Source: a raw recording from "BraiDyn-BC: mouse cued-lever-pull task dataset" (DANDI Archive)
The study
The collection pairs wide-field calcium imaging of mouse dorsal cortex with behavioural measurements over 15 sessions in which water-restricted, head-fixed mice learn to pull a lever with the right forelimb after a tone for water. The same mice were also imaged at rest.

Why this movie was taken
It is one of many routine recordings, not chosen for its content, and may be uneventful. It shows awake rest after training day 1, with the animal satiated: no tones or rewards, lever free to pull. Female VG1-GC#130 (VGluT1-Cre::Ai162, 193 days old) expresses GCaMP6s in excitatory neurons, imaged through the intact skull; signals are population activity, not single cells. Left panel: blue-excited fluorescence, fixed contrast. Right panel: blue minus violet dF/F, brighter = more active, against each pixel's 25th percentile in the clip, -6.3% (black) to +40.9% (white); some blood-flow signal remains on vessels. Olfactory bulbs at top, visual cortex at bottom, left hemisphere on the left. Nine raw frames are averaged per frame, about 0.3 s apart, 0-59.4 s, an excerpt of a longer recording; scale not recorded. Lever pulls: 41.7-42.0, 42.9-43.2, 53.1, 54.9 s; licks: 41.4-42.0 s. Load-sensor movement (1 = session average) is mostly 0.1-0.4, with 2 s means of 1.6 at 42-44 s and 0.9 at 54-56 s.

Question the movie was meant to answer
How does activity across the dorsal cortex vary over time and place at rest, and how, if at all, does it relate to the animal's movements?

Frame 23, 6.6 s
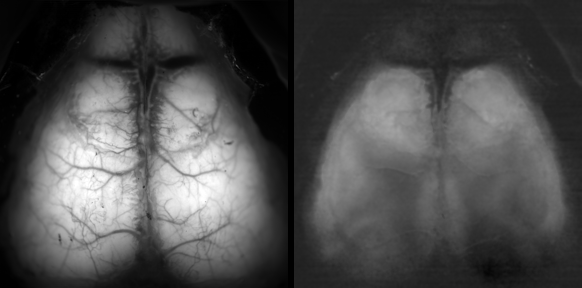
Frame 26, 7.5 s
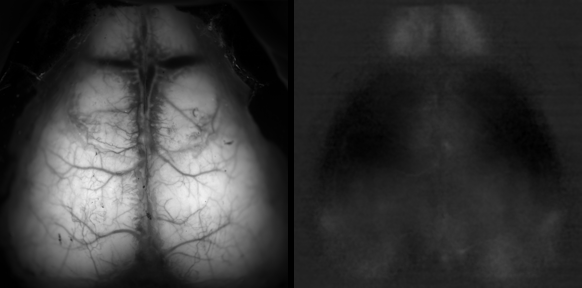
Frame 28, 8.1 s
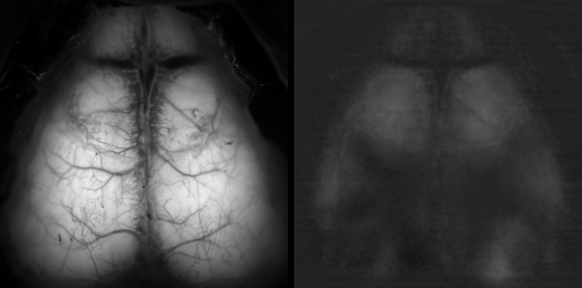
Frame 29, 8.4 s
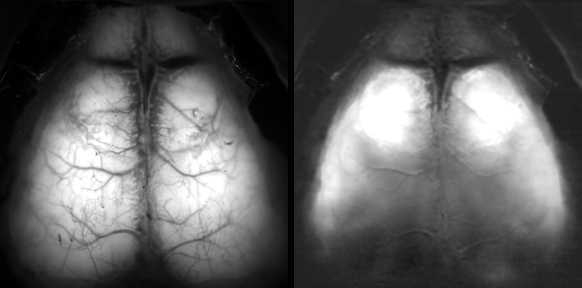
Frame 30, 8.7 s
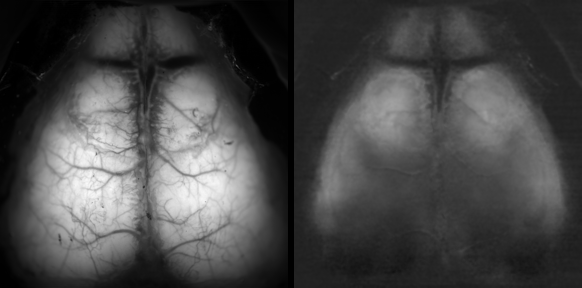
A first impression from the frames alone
Very brief, bilateral anterolateral bursts with no logged movement, the largest beyond 40.9% dF/F. Seen: frontal and lateral excitatory populations jump within one or two 0.3 s steps, nearly symmetrically, and lose about half the signal in roughly 0.3 s. They are far larger than activity around most pulls, and raw fluorescence brightens too. Known: interictal-like events in some GCaMP6 lines are brief, symmetric and favour anterolateral cortex. Inference: these may be interictal-like discharges, synchronized resting volleys or facial twitches; the small tissue shift at 8.4 and 39.0 s keeps a twitch possible. If abnormal, resting correlations from this mouse could be distorted.

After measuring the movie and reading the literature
Brief two-sided frontal flashes in a resting mouse
In a resting mouse, large half-second flashes of activity appear on both sides of the brain at once, seven of eight with no recorded movement; they resemble epilepsy-like events known from some calcium-sensor mice, but neither epilepsy nor a small unrecorded twitch could be tested here.

Whether these events are epileptic could not be tested: there was no field potential, video or full-rate trace.

What is seen: in a resting mouse (VG130), excitatory cortex fires brief bilateral volleys. At 8.4 s frontal signal goes from 8 to over 40% in one 0.3 s step and is near 4% after 0.6 s more; frontal left and right correlate at 0.99. Eight of nine frontal peaks above 10% are 0.5-0.7 s wide. Seven of eight maps resemble each other; the 17.1 s event is posterior and does not. The violet reference barely changes and the olfactory bulb hardly brightens, so this is calcium signal. Simulated frame averaging leaves slow events slow.

Seven of eight events are away from any logged pull or lick, and load in their 2 s bins is not raised (p = 0.92). Over three VG130 clips that is 9 of 12. A brief twitch would escape both measures. The tissue shift that suggested a twitch follows the brightness gradient even in mice without events, so it decides nothing.

VG127 at rest has 10 of 12 brief peaks, but 6 of 10 sit at pull onsets (p = 0.008) and its maps vary. VG73 (0 of 5) and VG85 (0 of 10) have none; there large frontal activity is slow and grows with width. With two mice against two, and rest mixed with task, age, cohort and individual cannot be separated.

Interictal-like discharge (47%) and ordinary arousal or movement-onset volleys (45%) are nearly tied. For the first: brevity, size, rate, symmetry and common anterolateral site, as in Steinmetz 2017, and VG130's independence of logged behaviour. Against it: sizes are graded, not a separate cluster; shapes vary; on day 4 only 1 of 10 large peaks is brief, at the tone; VG127 follows pulls.

The source paper says its animals showed no such aberrant activity, citing a supplementary figure I could not see. One clip does not refute that. The Ai162 line paper it cites was unreadable. What is left as new is a candidate case of a known kind in one mouse.

Decisive test with existing data: 30 Hz traces of all 25 mice, prominence against width, aligned to the deposited videos; then field potential in VG130's line.

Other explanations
1) Physiological arousal, startle or movement-onset volleys, including facial, whisker or postural movements not logged: about 45%. For: in VG127, 6 of 10 events lie within -0.3 to +0.6 s of a pull onset (null 0.21, p = 0.008) and 8 of 10 within 0.6 s of any pull or lick, though chance already gives 5.7 (p = 0.089); the VG130 events at 53.1 s, day 5 37.2 s and day 4 3.9 s fall at a pull or tone. Against: 9 of 12 VG130 events have no logged behaviour nearby and no load rise; 17 of 18 pulls on day 5 have no event. 2 s load means can hide a twitch, and a discharge could itself cause a jerk.
2) Drowsiness-like synchronous volleys in a satiated mouse: about 5%. For: quiet mouse, frequent undershoot. Against: seen in an actively pulling mouse and in the task.
3) Optical, blood-flow, motion or processing artefact: about 3%. Frame averaging cannot make a slow event brief: simulated FWHM 0.8 s reads 0.85 s and 1.5 s reads 1.52 s.

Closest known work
PMC5604087 (Steinmetz 2017; opened, several passages) is nearest: brief, >10% widefield, usually bilateral and anterolateral events at about 0.1-0.5 Hz, without obvious behaviour. Differs: LFP support and a distinct, stereotyped cluster there, neither here; mostly Emx1-Cre;Ai93; Slc17a7-Cre;Camk2a-tTA;Ai93 in 1 of 5, Slc17a7-Cre;Ai95 in 0 of 7; Ai162 not in its line list or incidence table. What is left as new: only candidate events in one (perhaps two) VGluT1-Cre::Ai162 mice. PMC12307678 (source; opened): same genotype, reports absence. PMC6086366 (Daigle 2018, Ai162 line paper): attempted, not available, so it may already report this. PMC5550430 (drug-induced interictal events, widefield; abstract only). PMC10592480, PMC6510533 (normal awake cortex-wide or bilateral fluctuations; abstracts only): the physiological alternative.

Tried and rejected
Not runnable: LFP, 30 Hz traces, video, whole recordings, Fig. S2, Daigle 2018.
Came out against interictal: separate amplitude cluster not found; VG127 pull locking and map variability (median pair r 0.62, min 0.07); unlike map at 17.1 s; day 4 event at the tone.
Came out against movement in VG130: pull locking 1 of 8, null 0.06, p = 0.39; load not raised. My first draft called the load slightly raised in some event bins; tested, it is not.
Lamp, blood-flow, duplicate-frame: rejected. Tissue shift as twitch evidence: not usable; a synthetic 0.2 px shift read 0.22 px. Thresholds 8-20% and 0.75-1.2 s: VG73 has at most 1 brief peak at any setting; VG85 1-4 of 12 at >8% and 2 of 10 at 1.2 s, so the contrast needs a cut below about 1 s. Isolated brief visual or parietal peaks occur in VG73. First registration script failed.

